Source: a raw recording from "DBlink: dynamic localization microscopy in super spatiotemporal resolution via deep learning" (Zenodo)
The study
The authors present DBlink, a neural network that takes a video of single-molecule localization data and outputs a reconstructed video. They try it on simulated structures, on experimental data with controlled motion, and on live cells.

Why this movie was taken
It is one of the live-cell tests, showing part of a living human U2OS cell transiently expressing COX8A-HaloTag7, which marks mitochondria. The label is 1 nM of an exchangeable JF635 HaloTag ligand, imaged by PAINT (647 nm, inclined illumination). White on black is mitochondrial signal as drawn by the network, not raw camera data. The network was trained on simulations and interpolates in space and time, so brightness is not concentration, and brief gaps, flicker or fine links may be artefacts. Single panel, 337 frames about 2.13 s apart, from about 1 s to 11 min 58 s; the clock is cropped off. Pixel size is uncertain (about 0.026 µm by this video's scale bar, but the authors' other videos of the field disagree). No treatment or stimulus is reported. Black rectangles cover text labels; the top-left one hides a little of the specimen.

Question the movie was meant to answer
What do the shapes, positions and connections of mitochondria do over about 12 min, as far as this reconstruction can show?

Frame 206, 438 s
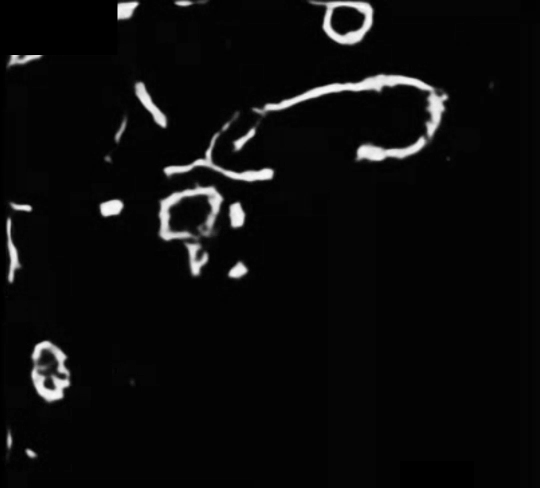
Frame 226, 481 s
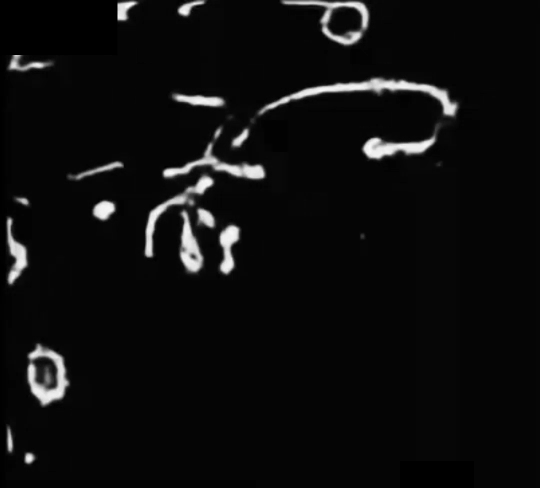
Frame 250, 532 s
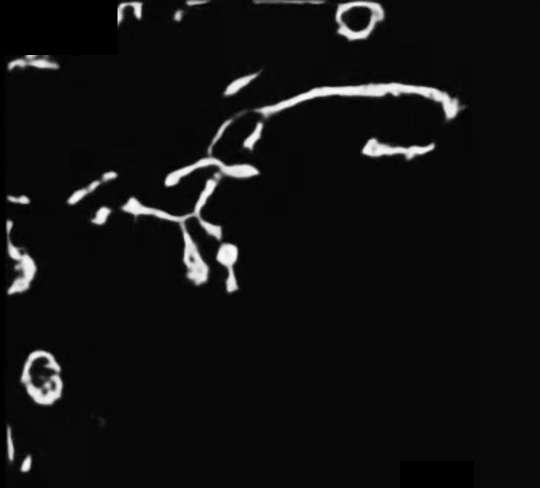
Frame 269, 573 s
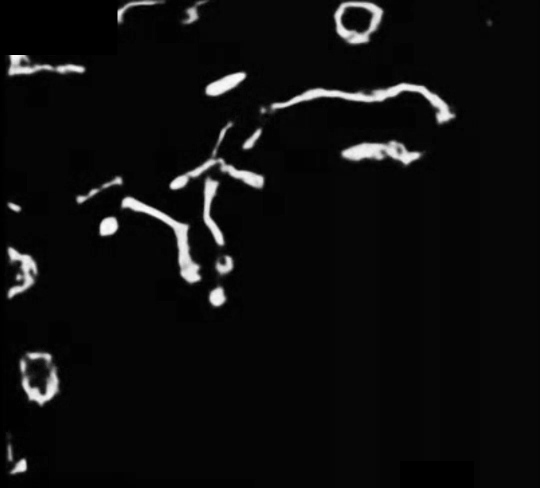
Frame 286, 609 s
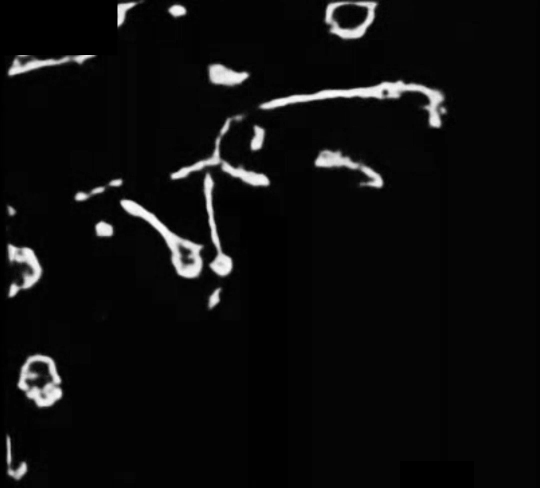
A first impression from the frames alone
A four-armed mitochondrion resolves into an H and then two bent tubules, like a change of partners at a junction. Seen: after the large ring opens, four arms (former rim, short upper piece, side piece, drop-shaped body) meet near one point at about 492 s. By 532-554 s the meeting point has become two three-way forks joined by a thin bridge. The bridge breaks by about 566-573 s, leaving rim plus drop-shaped body as one smooth tubule and upper piece plus side piece as the other. Inference: a four-way junction may have split into two three-way junctions and been cut at the strut between them, which would let a mitochondrion change which arms are paired without cutting any arm. The notes report a bridge breaking but not this reordering. Two bent tubules that only touched back to back would look alike.

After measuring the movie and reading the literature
Four mitochondrial arms end in new pairs, once
In one event in a neural-network reconstruction of one living cell, four mitochondrial arms pass through an H shape and end as two separate tubules with a new pairing, but whether they were ever truly joined, or met at one four-way junction, cannot be told.

The tests that would decide this, raw localizations and matrix continuity, cannot be run here. This is one event (1 of 1) in one cell, drawn by a network that interpolates in time and space, and that drawing could itself have produced the links and gaps.

What is seen is a lasting new arrangement. After the large ring opens, the drawn structure reads as a thread: rim, upper bend, side piece, and a weakly attached drop-shaped body (75-125 at frames 208-213). At the end rim and drop form one body, upper and side pieces another. The two are never linked above 43 in 74 of 74 frames after the break, and the first rounds into a ring. The H is clear at frames 250-263, about 532-560 s; its strut falls from 107 to 23 in one frame.

The step the first reader inferred is the weak one. All four arms are linked in one compact meeting point only at frames 232-235, about 8 s. Then the side piece is off (236-241), then the drop (241-246), while rim and upper piece stay one trunk (182-193). At 247 the drop returns on the rim side and the H appears. As drawn, a tip meets the side of a tubule near an existing fork. The strut is thinner than the arms (3.75-4.5 against 6.5-8.25 px) and lengthens from 15 to 22 px before it breaks.

That order is itself uncertain. At a second cross in the same movie, a bar that ends intact drops below 70 for up to 10 frames and heals, longer than either 6-frame dropout here. That cross also looks four-armed, with links up to 208, yet becomes a bar and a separate rod with no change of partners. Microtubules, which do not fuse, appear with forks and struts too (by eye). In favour of a real link, the H strut held 99-157 while lengthening and failed in one frame, whereas the link at the cross faded over about seven frames; that is one case against one. A blurred episode at 221-227 means the starting pairing rests on position, and the rim-drop link dips at 278-283 in my measure.

If membranes did join, only known reactions are needed. The nearest paper opened finds about 96% of true HeLa branch points three-way and four-way nodes insignificant; joining followed by parting and parting of thin tubules are described. What is left is one followed case of re-pairing, of unproven continuity. The source paper could not be read beyond its record.

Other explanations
1. Contact, overlap or network fill-in without membrane exchange (about 45%). For: the left cross is drawn as an X with links up to 208 yet ends as a bar and a rod; its bar link fell below 70 in six separate runs and healed; microtubule crossings show forks and struts. Against: the cross link faded over frames 75-82 (166 to 13), while the H strut held 99-157 for 14 frames with nodes up to 22 px apart and then failed in one frame. That contrast is one event against one. The cross could itself have been a real junction, so it is not a clean control.
2. A true four-way junction that split into two three-way junctions and was cut at the strut (about 12%). For: all four arms linked for 4 frames; S and D dropouts are within the flicker range just given. Against: taken as drawn, S and then D come off before the H; four-way nodes are statistically insignificant in HeLa.

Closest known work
Nearest: PMC3486901 (opened). HeLa networks are built of tip-to-side three-way nodes; four-way nodes could arise by a tip joining a fork or by side-to-side fusion but are insignificant after correcting for overlay. Same: two three-way events suffice to make this H. Left as new: one followed case in which arms end re-paired, without proof of continuity.
PMC3359327 (opened): sequential fusion-fission ('kiss and run' and others) in HeLa and MEF cells. Differs: passages read do not track which arm ends with which.
PMC10998583 (opened): tension-driven parting of thin mitochondrial tubules, also counted in U2OS. Differs: a tail, not a strut between two forks.
PMC10184899 (opened): 4D network tracking with fission and fusion; no H-type reordering in passages read.
PMC8355327 (opened): apparent four-way ER branch points are probably tubules crossing at different depths. Same caution.
PMC7478960 (abstract only): KIF5B-driven mitochondrial tubulation.

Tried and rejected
- Four-way point splitting directly into an H: not the drawn sequence (S off 236-241, D off 241-246), but not excluded, since an intact bar shows dropouts up to 10 frames that heal.
- Two back-to-back tubules throughout: disfavoured, because R-U is a strong trunk before the H; not excluded, for the same reason.
- Strut as lingering blur: the left cross kept 54-125 over 11-14 px for three frames but faded gradually. Not excluded.
- Splice or repeated frame at the break: whole-image change at 263-264 is 3.26, inside the range of frames 228-271 (0.58-6.26); the largest, 6.26, is at 260-261, before the break. My earlier draft misplaced these values. An abrupt one-frame fall could still follow a compression or network-window boundary.
- Positive check on the link measure: clear tubules score 200 or more and plainly separate ones below 15. It failed or dipped for R-D at 278-283.
- Microtubule and ER movies: eye only, no rates.

